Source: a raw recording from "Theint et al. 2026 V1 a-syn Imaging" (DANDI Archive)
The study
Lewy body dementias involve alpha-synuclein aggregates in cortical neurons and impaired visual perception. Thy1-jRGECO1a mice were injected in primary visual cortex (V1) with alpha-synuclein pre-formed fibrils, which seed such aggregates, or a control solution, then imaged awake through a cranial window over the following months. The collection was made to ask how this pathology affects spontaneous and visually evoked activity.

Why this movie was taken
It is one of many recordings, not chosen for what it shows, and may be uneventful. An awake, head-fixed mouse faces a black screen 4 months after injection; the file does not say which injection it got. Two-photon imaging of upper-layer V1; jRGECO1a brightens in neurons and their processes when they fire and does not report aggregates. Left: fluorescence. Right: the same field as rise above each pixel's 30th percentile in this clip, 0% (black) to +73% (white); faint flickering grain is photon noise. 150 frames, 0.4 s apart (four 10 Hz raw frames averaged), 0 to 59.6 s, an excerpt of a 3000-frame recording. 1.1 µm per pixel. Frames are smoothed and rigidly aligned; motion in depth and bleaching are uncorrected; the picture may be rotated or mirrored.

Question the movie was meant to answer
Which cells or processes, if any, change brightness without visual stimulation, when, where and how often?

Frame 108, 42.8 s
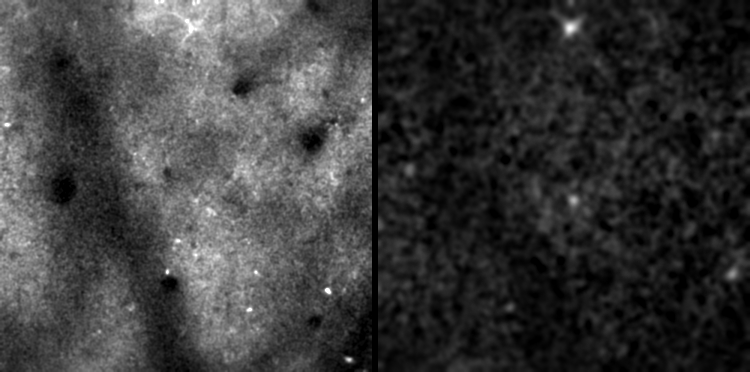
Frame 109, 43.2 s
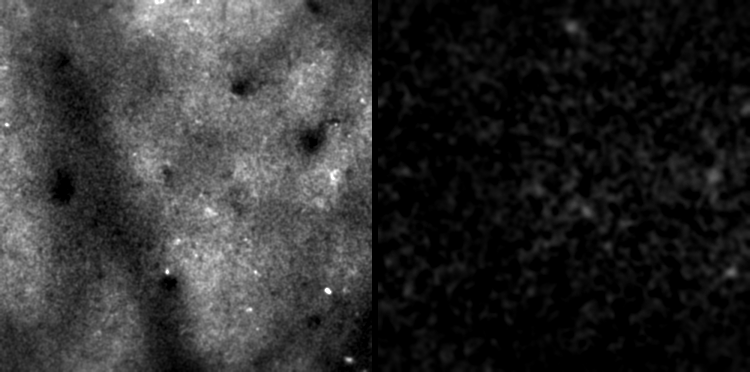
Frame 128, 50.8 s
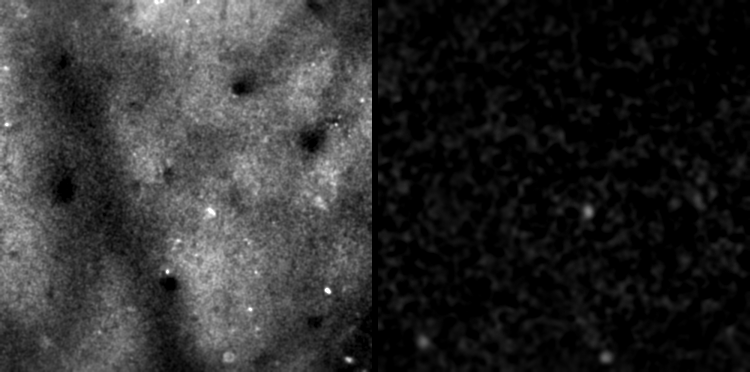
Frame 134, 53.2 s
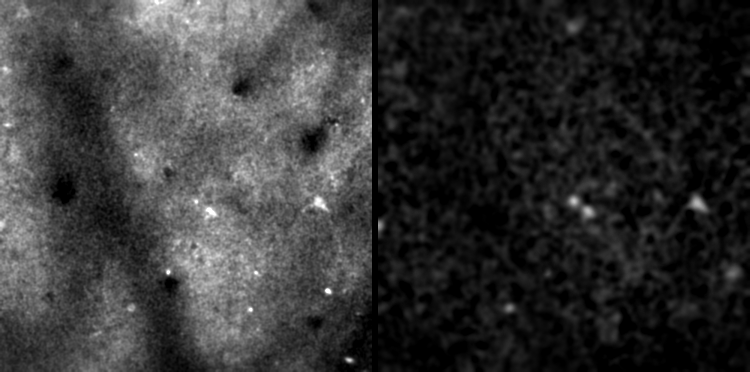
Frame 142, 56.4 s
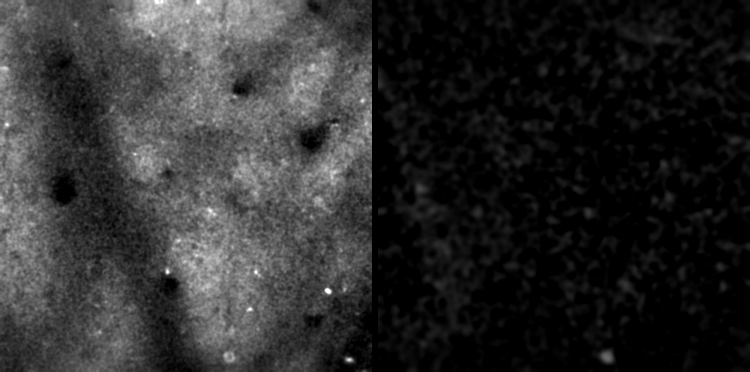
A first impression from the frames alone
The same scattered set of sites appears to light up together twice, at 42.8 s and 53.2 s. Frames: at both times the neuropil lifts diffusely and apparently matching sites rise, about 10 s apart; the lower-shadow match is the weakest. The tissue-edge spot also appears at 24.4 s, during another lift. The notes treated these as separate spots. Inference: a small ensemble, or dendrites sharing an input, may have been recruited twice. The rival is one repeated depth displacement exposing the same structures. Texture looked unusual at 53.2 s but not at 42.8 s, which leaves room for real reactivation.

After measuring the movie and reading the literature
Four scattered brain spots flashed together twice
In a mouse facing a black screen, the same four widely separated spots in visual cortex brightened together twice, about 10 seconds apart; brief shared nerve activity explains this better than tissue movement, but two of twelve activity episodes cannot show that the spots form a fixed group.

What cannot be shown comes first. There is no behaviour record, z-stack or remaining 2400 raw frames here, and when every pair of frames is searched with frame and site totals kept, the best overlap in this clip is not unusual (p = 0.23). A fixed ensemble is therefore not established.

What is seen is sound. The same four sites brighten at 42.8 s and 53.2 s, matching within 1-2 pixels and standing out in the fluorescence after local background is removed. The lower site at 42.8 s is the weakest. These are 2 of 12 episodes in which any of the four is active; in the other 10 only some take part. Star and edge fire at frames 8 and 65 without mid or low, and star, mid and edge rise again at 44.0 s without low. At 24.4 s only the edge site of the four rises.

Neuronal calcium is the best reading. Sites rise within one or two frames and fall at different rates, as expected of an indicator with a half-decay of 110-180 ms in these mouse lines and not of one displacement. Forty static puncta show no common change at either moment, although the same measure responds at frames 14 and 18, where texture also drops. Against this, texture is 2 sd low at frame 133, and the residual textures of the two moments are somewhat alike (97th percentile). A very local depth change cannot be excluded.

Shared recruitment has mixed support. Sites chosen from either moment find the other as best distant match, even without the star, and an amplitude-weighted whole-clip test gives p = 0.0015. An unweighted test gives p = 0.12, and seed tests without the star give p = 0.05-0.55. Outside the events only star and edge remain correlated. All five other movies, from this mouse and three others, show excess shared activity against circular shifts, and none is exceptional once totals are kept. Moments of general activation are enough; their driver is untested. Larger neuropil lifts leave the sites quiet, so they do not simply mirror background.

Processing is unlikely to have made the spots, but averaging four raw frames limits synchrony to 0.4 s, and the excerpt limits the count to two.

The nearest paper opened describes recurring spontaneous ensembles in awake mouse V1. What is left is one small example in another indicator. Branches of one tuft co-fire in darkness, but distance and partial participation argue against one neuron for all four. The source paper could not be opened and the injection is not stated, so nothing here bears on alpha-synuclein.

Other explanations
1. One repeated depth displacement: about 5%. For: frame 133 texture is 2.0 sd low, and residual texture of 108 and 134 is alike (r = 0.022, 97th percentile; adjacent frames average 0.023). Against: steady puncta with a working positive control, unlike decays, lateral shift 0.2 px or less. No z-stack, so not excluded for a very local displacement.
2. Chance coincidence of independently active sites, picked by eye: about 15%. For: p = 0.23 after all pairs, p = 0.12 unweighted. Against: p = 0.0015 weighted, cross-seeding in both directions.
3. One neuron's apical tuft cut at several points: about 4% for all four. For: the star is branched at 108 and tuft branches co-fire nearly fully. Against: the star lies about 190-325 um from the others (from positions), and mid and low miss star's events at 8 and 65. Star plus edge as one cell remains possible.
4. Processing artefact: about 1%. Baselining, smoothing and the dF/F panel cannot place the same spots twice, and the signal is in the left panel. Averaging four raw frames can, however, make events up to 0.4 s apart look simultaneous.

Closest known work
Nearest, PMC8376248 (passages read): recurring ensembles in spontaneous activity of awake mouse visual cortex before a static blue screen. Same: scattered units co-active more than once without a changing stimulus. Differs: GCaMP6 layer 2/3 cell bodies, 5-min sessions, shuffle-tested sets; no fibril model. Left as new: only this one example with jRGECO1a, including a branched process, in a mouse of unstated injection.
PMC6974354 (passages read): branches of one V1 layer 5 tuft co-fire (mean r about 0.92), also in darkness. Differs: identified single neurons; here r between sites is 0.18-0.56.
PMC8643497 (passages read): striatal fibril seeding, somatosensory cortex; pair correlations raised during whisking, unchanged when stationary. Differs: area, seeding site, cell bodies.
PMC6181368 (passages read): the indicator mice; fast decay, higher expression in layer 5 than in layer 2/3.
PMC4191794: tried, not in the collection.

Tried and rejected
Circular shift on the four chosen sites (joint p below 0.001): discounted, because the sites were chosen from the events. Hold-out with the two events removed: star-edge still correlated (r = 0.36, no shift as high); star-mid (0.03, p = 0.33) and star-low (0.11, p = 0.15) not. Unweighted onset overlap: p = 0.12. Lower-right mid punctum: active through much of the clip, not counted. Neuropil bleed-through: r with global lift only 0.06-0.22 outside the events. Depth: individual puncta mostly within |z| of 2 but with exceptions (2.1 at 134; 2.5 and -3.0 at 109), so 40 puncta were pooled and the measure was given a positive control. The texture calibration replaces texture synthetically and does not convert to micrometres.

